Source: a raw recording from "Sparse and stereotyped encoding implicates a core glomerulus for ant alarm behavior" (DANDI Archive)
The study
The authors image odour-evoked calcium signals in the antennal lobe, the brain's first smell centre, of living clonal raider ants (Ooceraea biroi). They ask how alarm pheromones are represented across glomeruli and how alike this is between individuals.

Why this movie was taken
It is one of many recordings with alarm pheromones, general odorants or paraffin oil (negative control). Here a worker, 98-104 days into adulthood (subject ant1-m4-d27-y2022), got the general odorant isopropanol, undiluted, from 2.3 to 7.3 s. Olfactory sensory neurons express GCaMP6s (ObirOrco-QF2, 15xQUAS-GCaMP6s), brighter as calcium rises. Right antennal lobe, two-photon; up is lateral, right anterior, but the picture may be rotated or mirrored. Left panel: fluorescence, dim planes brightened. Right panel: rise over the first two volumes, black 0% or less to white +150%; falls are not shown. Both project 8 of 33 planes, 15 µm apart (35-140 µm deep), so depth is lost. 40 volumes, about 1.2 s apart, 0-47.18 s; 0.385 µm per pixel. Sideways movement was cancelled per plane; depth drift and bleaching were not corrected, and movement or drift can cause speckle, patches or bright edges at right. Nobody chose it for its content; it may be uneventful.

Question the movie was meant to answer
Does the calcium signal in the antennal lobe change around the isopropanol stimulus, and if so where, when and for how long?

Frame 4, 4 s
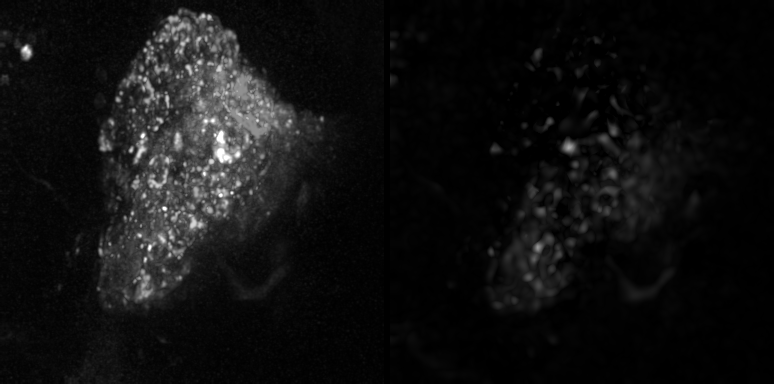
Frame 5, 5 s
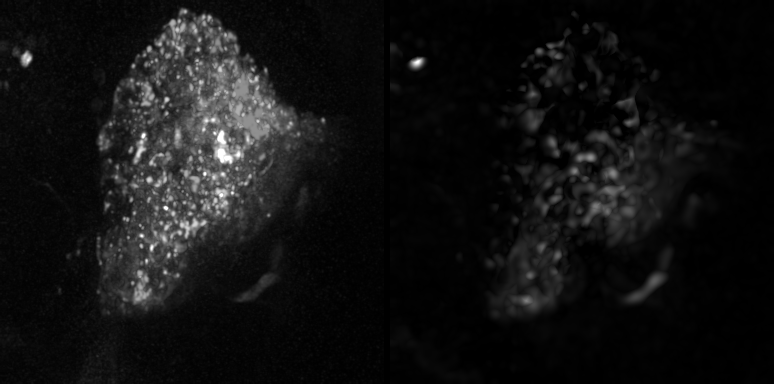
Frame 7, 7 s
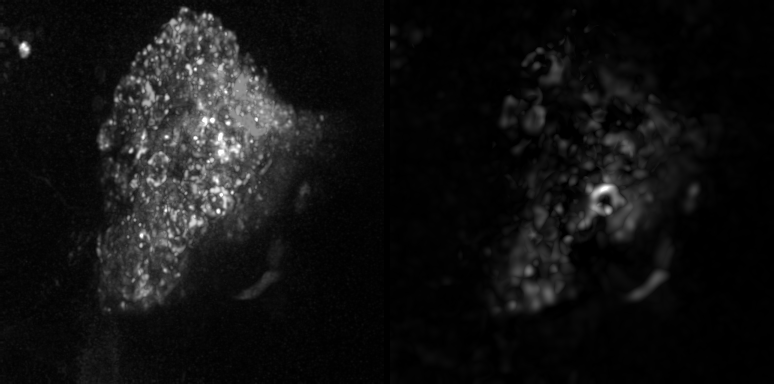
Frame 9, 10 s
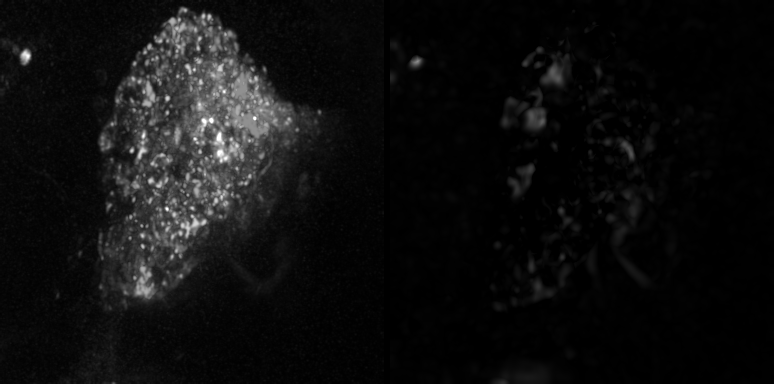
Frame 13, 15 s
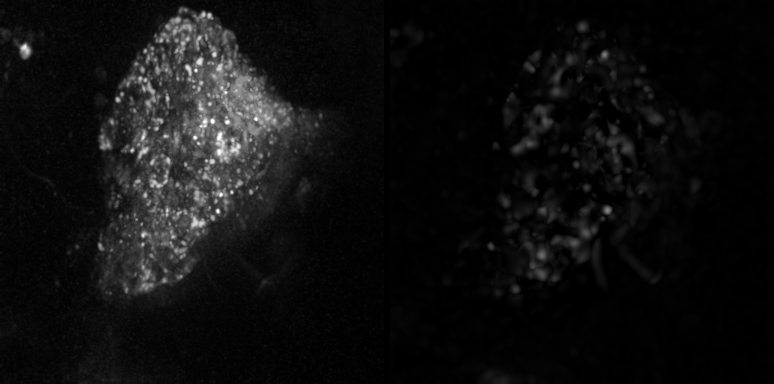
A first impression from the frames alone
One glomerulus-sized signal outlasts the odour and seems to peak after offset. Seen: the patch appears about 2.5 s after odour onset, keeps its place through several displacements, is strongest around 10-11 s (after the 7.3 s offset), fades through 16 s and does not return clearly in the 25, 28, 45 or 47 s surges. Known: GCaMP6s decay over a second or so would not by itself stretch a 5 s response to about 10 s after offset. Inference: long-lasting sensory neuron firing, slow presynaptic calcium clearance, or undiluted vapour lingering at the antenna. A slow local displacement is not excluded.

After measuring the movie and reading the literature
A smell signal that outlasts the smell
In one trial of one ant, a small spot in the brain's smell centre brightened about 2.5 seconds after isopropanol vapour was switched on and stayed brighter for about 8 seconds after it was switched off, probably because of nerve activity, although movement of the tissue is not fully excluded.

This is one trial in one ant, and the decisive tests, registering all 33 planes and repeating the odour, could not be run. The claim that the signal peaks after the odour did not survive: against the best-matched frames during the odour, the patch is higher in 2 of 5 later frames, both during a depth excursion, and lower in 3 of 5.

What remains is a patch about 8 um across on the left edge of the lobe. It rises at 4.8 s, 2.5 s after the nominal odour onset, runs at 20-41% through frame 13 and fades to near zero by 22 s. Most other flicker in the movie comes from the lobe moving in and out of focus, so I compared each frame after the odour with the two later frames whose lobe texture elsewhere was most alike. For 9.7-15.7 s the patch was brighter by more than 10 points in 12 of 12 pairs. For the next three frames it was so in 0 of 6. In the whole lobe only 124 of 38,222 pixels passed in at least 80% of pairs: 97 of them in this patch and 27 in a second spot at (165,75). The weaker neighbour named by the first reader failed (8 of 18). The oil trial of the same ant had no passing pixel.

The test is not clean. It passed some pixels in 5 of 16 later blocks without odour, up to 72. The left panel agrees in 17 of 18 pairs but by only 10% on average at the centre. Of two other ants given isopropanol, neither clearly repeats it.

The display could contribute. The right panel takes the largest change among 8 planes, 15 um apart, against two volumes only, and cuts off falls, so a bright fibre entering one sampled plane can look like activity. Matched later frames pass through the same projection, which argues against a simple global depth shift, but a slow local distortion could still produce it. I put real odour-evoked calcium at 65-70%.

The cause is untested. Undiluted vapour may have lingered at the antenna. Alternatively, terminals may simply recover slowly: in flies, strong odours prolong calcium in these terminals (PMC4994068), and prolonged responses are a median 27% of axonal responses even with near-rectangular pulses. In another ant, projection neurons can peak after the stimulus and return over seconds. The source paper could not be read. What would be new is only the species, the odour and the roughly 8 s tail.

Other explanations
1) Slow local displacement or depth change, about 25%: whole-lobe texture matching does not exclude local distortion; the centroid moves in frames 15-16; the highest frames coincide with a depth excursion; left-panel rise at the centre averages only 10%. Against: 12 of 12 matched pairs in frames 9-14 and 8 of 8 in frames 5-8.
2) Chance or spontaneous event, about 5-10%: the test passes some pixels in 5 of 16 later blocks, including 18 px in this movie and 72 px in oil, never 124.
3) Air or valve response, under 5%: absent in 1 of 1 oil trial.
4) If calcium: delivery lag. Follow-up Methods give a 3 s delay and 5 s duration, so onset may be about 1 s later than captioned; this shortens but does not remove the tail. Residual vapour is unmeasured and would explain it simply. GCaMP6s decay alone seems too short (established knowledge, not tested).

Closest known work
Nearest: PMC4994068 (opened, passages): in Drosophila, strong odour pulses give sustained peripheral firing and substantially prolonged presynaptic calcium in receptor-neuron terminals. Same: terminals, strong odour, calcium outlasting it. Differs: fly, ethyl butyrate, 1 s pulses. Left as new: only the species, odour and the roughly 8 s tail, from one trial.
PMC5960692 (opened, passages): fly receptor-neuron axons, prolonged responses a median 27%, off responses 44%, with measured near-rectangular pulses. Differs: species, diluted odours, 10 s pulses.
PMC2841603 (opened, passages): ant Camponotus fellah projection neurons, some maxima after odour end, returns over several seconds. Differs: output neurons, other odours, 1 s.
PMC11265976 (opened, passages): same species; slower 3-hexanone decline in old ants. Differs: odour, glomerulus.
PMC3499765, PMC5696509 (opened, passages): receptor-neuron dynamics, less close.

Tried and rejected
Peak after offset: not upheld (2 of 5 matched frames, both in a depth excursion). A group of five edge patches: withdrawn, four of the profile-matched spots fail (8, 6, 4, 2 of 18). Profile correlation as proof: shifted profiles reach r 0.9 once in oil. Repeat in another ant by r 0.95: withdrawn as a repeat, 0 pixels pass the 80% rule. Persistence to 20 s: weakened, frames 15-17 exceed matched frames by only 3-7 points at the centre. Texture PCA regression: positive in frames 9-12, less steady with 2 components. Window-score scan: null maxima reach 20 in windows with late surges, against 22.8 at the patch.

